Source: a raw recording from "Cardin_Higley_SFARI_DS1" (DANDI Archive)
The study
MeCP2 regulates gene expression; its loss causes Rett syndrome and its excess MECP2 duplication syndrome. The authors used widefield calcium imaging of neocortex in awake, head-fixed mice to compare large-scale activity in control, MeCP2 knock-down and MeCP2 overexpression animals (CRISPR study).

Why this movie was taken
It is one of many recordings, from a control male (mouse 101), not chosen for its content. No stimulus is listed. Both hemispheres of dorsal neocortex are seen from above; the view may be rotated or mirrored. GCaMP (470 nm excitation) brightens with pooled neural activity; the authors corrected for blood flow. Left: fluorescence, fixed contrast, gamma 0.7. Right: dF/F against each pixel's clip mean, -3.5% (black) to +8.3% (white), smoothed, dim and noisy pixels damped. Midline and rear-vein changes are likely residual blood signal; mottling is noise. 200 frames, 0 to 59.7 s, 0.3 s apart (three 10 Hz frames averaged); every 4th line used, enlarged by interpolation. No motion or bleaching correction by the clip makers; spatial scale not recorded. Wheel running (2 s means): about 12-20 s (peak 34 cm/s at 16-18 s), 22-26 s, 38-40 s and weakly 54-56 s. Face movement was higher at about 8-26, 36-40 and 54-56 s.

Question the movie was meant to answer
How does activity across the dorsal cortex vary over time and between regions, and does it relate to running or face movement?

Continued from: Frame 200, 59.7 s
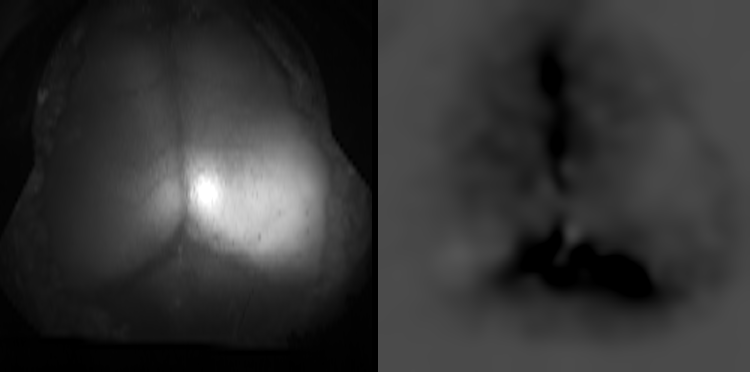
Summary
Cortical areas share activity through callosal, long-range and thalamic connections, while arousal systems set their excitability. GCaMP reports the pooled calcium that follows firing. In this control mouse the cortex mostly switched as a whole between quiet and active states. It began quiet (0 to 7.5 s), with flickers at 1.5 and 3.6 s, then burst briefly at 8.7 s as face movement rose. Around the first run it surged (13.2 s), dipped (14.1 s), rebounded (14.7 s) and held about +2.5 to 7% over most of both hemispheres until 18.9 s. The second run brought renewed activity (23.7 s), the third a brief surge (39.0 s) and the fourth a rise at 54.6 to 54.9 s. Between and after runs activity fell back to a resting level about 1 to 2% below the clip average (21.6, 26.1, 27 to 36 and 58.2 s). Arousal, motor signals and sensory feedback probably drove the surges. Blood or brain movement probably inflated the largest ones.

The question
The movie answers partly. Activity varies mainly as cortex-wide rises and falls, and all four runs coincide with a rise (14.7, 23.7, 39.0 and 54.9 s). In 2 s averages it follows running speed closely (correlation 0.90) and face movement nearly as well (0.84); another clip of this mouse (0.89 and 0.71) and one of another control (0.90 and 0.95) agree. Moment to moment the match is loose: activity dips at 14.1 s during running, and weak running at 54.9 s brings a momentary +3 to 3.5%. Face-movement onset coincides with brief rises at 8.7 and 36.9 s, but continued face movement without running does not sustain activity (10.8 s). Regional differences are small: frontal cortex lags at 13.2 s, and one posterior-lateral area rises alone at 46.8 to 47.4 s. The rear veins and tissue beyond the cortex vary with it, so part of the shared signal may not be neural; GFP, which does not report calcium, also brightens about 1% at locomotion onset in visual cortex (PMC12119086). Vessels and cortex differ at 26.1 s (veins bright, cortex low) and 54.6 s (the reverse), favouring a neural component. One clip and 2 s averages leave cause and order unresolved.

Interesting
First, the falls after runs (21.6, 26.1 and 58.2 s) look like undershoots but are no deeper than lows during long stillness (29.1, 33.6 to 36.3 and 41.7 s). Returning to rest explains them without extra inhibition, and in other work spontaneous stopping brought no cortex-wide drop below rest (PMC10120783). Confidence is moderate. Averaging many run offsets against a session-long resting baseline would test it.

Second, brief cortex-wide rises precede running at 8.7 and 36.9 s. They may mark arousal shifts that face movement reveals. Confidence is low to moderate: there are two events, both with vessel changes. Frame-resolved whisker and pupil tracking with acetylcholine or noradrenaline sensors could establish order.

Third, the rear veins brighten during the runs and darken in abrupt steps during stillness (28.5 to 29.1 and 33.6 s), often with the cortex. Locomotion quickly lowers haemoglobin in large draining veins in other mice (PMC11931294), which would brighten them; refilling would darken them. Confidence is high for the pattern, low for its cause. Reflectance imaging of haemoglobin with motion registration would separate blood from brain shift.

